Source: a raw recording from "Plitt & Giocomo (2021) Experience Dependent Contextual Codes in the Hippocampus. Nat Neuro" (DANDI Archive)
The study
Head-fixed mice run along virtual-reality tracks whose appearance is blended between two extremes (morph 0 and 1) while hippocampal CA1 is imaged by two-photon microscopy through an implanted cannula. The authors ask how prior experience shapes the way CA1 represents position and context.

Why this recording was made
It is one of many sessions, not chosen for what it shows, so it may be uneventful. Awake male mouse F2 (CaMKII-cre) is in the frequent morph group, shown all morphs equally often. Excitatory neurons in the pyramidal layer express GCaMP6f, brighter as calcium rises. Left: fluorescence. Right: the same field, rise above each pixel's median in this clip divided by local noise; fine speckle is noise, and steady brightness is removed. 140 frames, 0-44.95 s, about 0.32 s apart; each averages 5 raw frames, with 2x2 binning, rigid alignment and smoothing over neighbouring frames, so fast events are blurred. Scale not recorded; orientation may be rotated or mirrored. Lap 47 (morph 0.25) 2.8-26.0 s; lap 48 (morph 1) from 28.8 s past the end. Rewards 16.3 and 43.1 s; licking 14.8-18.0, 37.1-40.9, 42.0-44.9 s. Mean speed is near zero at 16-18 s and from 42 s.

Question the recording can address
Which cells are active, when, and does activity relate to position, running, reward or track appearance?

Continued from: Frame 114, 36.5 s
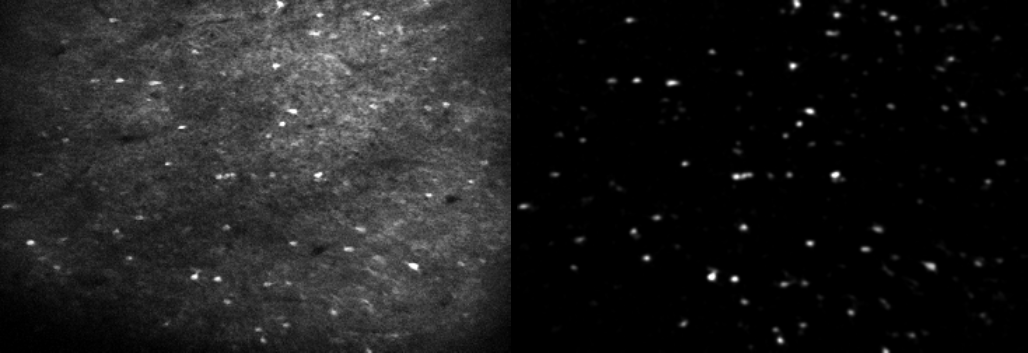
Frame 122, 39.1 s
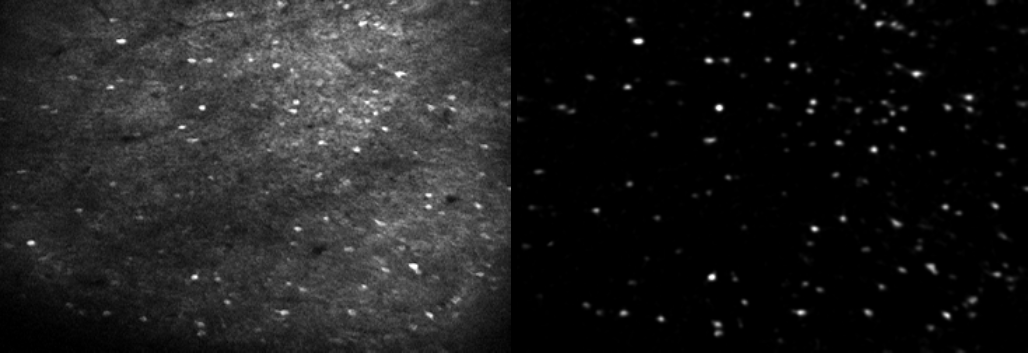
CA1 runs through lick onset at 37.1 s with another staggered handover, much as it did in lap 47, and no field-wide burst accompanies the licks. Right of centre, two cells that are faint at 36.5 s are already rising by 36.9 s, and one is very bright by 37.5 s. More neighbours above and to the right join by 37.5 s, making recruitment locally dense. The first two precede licking, while the others are too close to it to rule out a contribution.

Later recruits keep arriving: an upper-middle cell is strong by 37.8 s, a far upper-left cell by 38.2 s, and one below the centre by 39.1 s. Some of these outlast brief cells such as a lower-edge one, bright at 37.5-38.5 s and well past its peak by 39.1 s. Since the mouse is still running at about 25 cm/s, passage through successive fields could still drive this.

The diagonal pair separates, one cell dimming by 37.5 s and its partner only after 38.2 s, so their shared onset does not imply a shared firing period.

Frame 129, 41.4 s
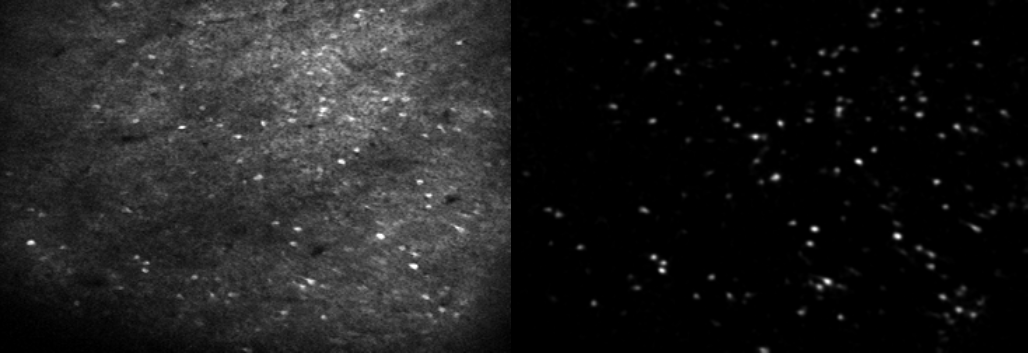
CA1 keeps handing over between pyramidal cells through the end of the licking bout at 40.9 s, with no field-wide change when licking stops. Right of centre, a soma bright until 40.1 s declines as a close neighbour goes from silent at 40.1 s to strong by 40.7 s and stays so. Below them, an elongated profile fades while the soma beside it climbs to a longer-lasting peak. Offset place fields could produce both exchanges.

A lower-left pair and a lower-middle cluster strengthen by 40.7 s, before licking ends, and remain active afterwards, so ongoing licking is not needed to sustain them. Two cells near the centre become bright only at 41.4 s, during the pause in licking and before both the reported stop and reward. Continued approach through the track could recruit them, but slowing or anticipation could too.

The strong upper-left cells of 39.1 s have mostly faded, whereas one right-hand lower cell stays bright throughout, so it probably keeps spiking.

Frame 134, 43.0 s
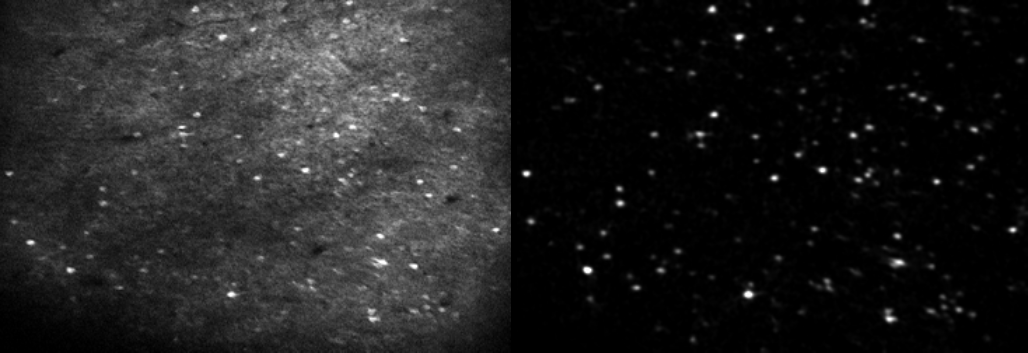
CA1 keeps recruiting pyramidal cells as the mouse finishes its approach and resumes licking at 42.0 s, while earlier approach cells fade. The lower-middle cluster weakens steadily. A soma to its left climbs from faint at 41.4 s to very bright by 42.0 s, and one near the centre follows from faint at 41.7 s; both stay bright. Their first rise precedes lick onset, so final approach or anticipation is a better candidate trigger than licking.

Other cells join after 42 s. In the lower right, an elongated profile and a cell below it strengthen through 43.0 s, while cells in the upper middle emerge around 42.7 s. Their rises begin before reward at 43.1 s, so reward delivery cannot have started them; slowing, licking or expectation could.

This recruitment need not mean that CA1 goes on recruiting at a standstill. The reported mean speed is near zero from 42 s, yet the recorded track position still advances by about 20 cm between 42.0 s and reward. The mouse was therefore probably still entering new stretches of track, although the two records disagree and the exact moment of stopping is uncertain.

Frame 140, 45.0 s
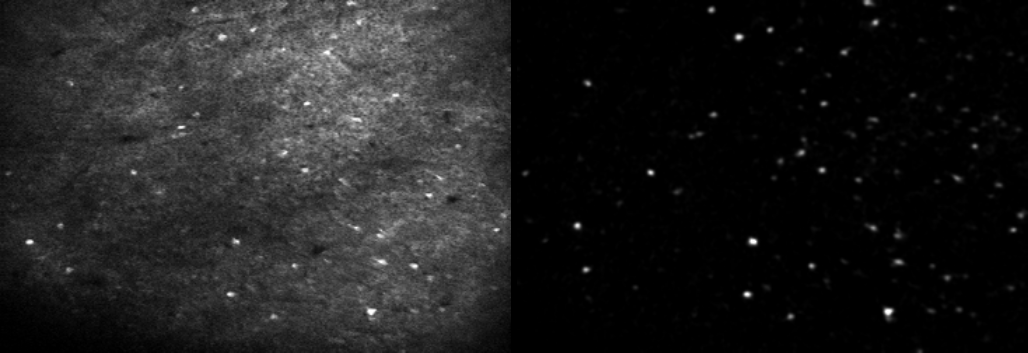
CA1 quiets while the stopped mouse licks after reward at 43.1 s, as it did in lap 47, and again no field-wide burst marks delivery. From about 43.7 s most active somata dim; some 45 active cells become about 25 by 44.6 s, and no cell clearly switches on after 44.0 s. In lap 47 the decline began within about a third of a second of reaching the reward site, here about half a second after reward. Slow calcium clearance explains a lag of that size. In other head-fixed mice, CA1 place cells fire about a third as fast in their fields when immobile as when running (PMC13400744), so immobility itself probably adds to the quieting.

A few cells buck the trend. One lower-middle soma goes from silent at 43.0 s to very bright by 44.0 s and stays so, and a lower-left soma is strong by 44.3 s. In a lower-right pair, the upper cell overtakes its neighbour by 43.7 s. They may reflect reward, consumption or the stopping place, but only two of the roughly 30 cells active now were active at the first stop, so they are not a fixed reward ensemble shared by the two laps.

Across both laps the network thins at the standstill. The cells involved differ, so place, time and track appearance remain unseparated.

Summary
CA1 pyramidal neurons fire sparsely under excitatory input and local inhibition, and GCaMP6f reports their bursts as somatic brightening lasting a second or more. Throughout the movie a small, changing set of some 20 to 65 cells was active while most of the sheet stayed at baseline. Cells took turns, many for one to two seconds and a few for seven or more (one from about 5 to 12 s), with no sweep across the tissue and little tendency for neighbours to fire together. Neither lap start (2.8, 28.8 s) nor the change to morph 1 reset the network. The set swelled to more than 60 cells just before the first reward, fell to about 20 at the standstill (17.5 s), then recovered to 35-40. It sank to just over 20 again at 24-25 s while the mouse ran fast, refilled between laps, and stayed near 45 through lap 48 before quieting from 43.7 to 44.6 s. Neither reward (16.3, 43.1 s) brought a field-wide burst.

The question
Partly. The movie shows well which cells are active and when. Running sets the pace: cells replace one another faster when the mouse runs faster (rank correlation 0.8 across two-second bins, similar in three of four other recordings checked), though brain motion could add to this. Running does not set how many cells are active, because the count is as low at 32 cm/s (24-25 s) as at the first stop. Reward does not drive the network as a whole, many approach cells start before licking (12.9-13.6, 35.2-36.9 s), and only two cells were active at both stops. Position is not demonstrated. Of nearly 400 cells active in each lap, 79 fired in both, and 15 of those peaked within 30 cm of the same place, against 12 expected by chance. Track appearance is not answered: remapping between morph 0.25 and morph 1 would give this result, but so would lap-to-lap variation, and there is one lap per morph.

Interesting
First, the gaps before the two laps share cells. The pattern at 26.5 s resembles that at 0 s more than any other two moments over eight seconds apart, about a dozen cells return, and a lower-edge soma is strong in both. These cells may mark the end of the track or the passage between laps, whatever the track looks like. I am fairly confident of the match, but not of its meaning, since it is one pair of gaps. Align activity to the gap over many laps and vary its length.

Second, the cell order of lap 47 does not return in lap 48. The same comparison does find repeats elsewhere: in another mouse running two laps of one identical morph, 21 of 53 shared cells kept their place against 7 by chance, and in another session of this mouse two morph 0 laps kept 8 of 14 against 4. Confidence in the mismatch is good, in its cause low. Compare repeated laps of morph 0.25 and of morph 1 in this session.

Third, two soma-and-process pairs brighten, and each process decays faster relative to its own peak (by 33.0 and 34.6 s). Calcium may clear faster in a thin dendrite, which has more membrane per volume. Confidence is moderate, because the processes are dim and there are only two. Image faster and trace the processes in a volume.

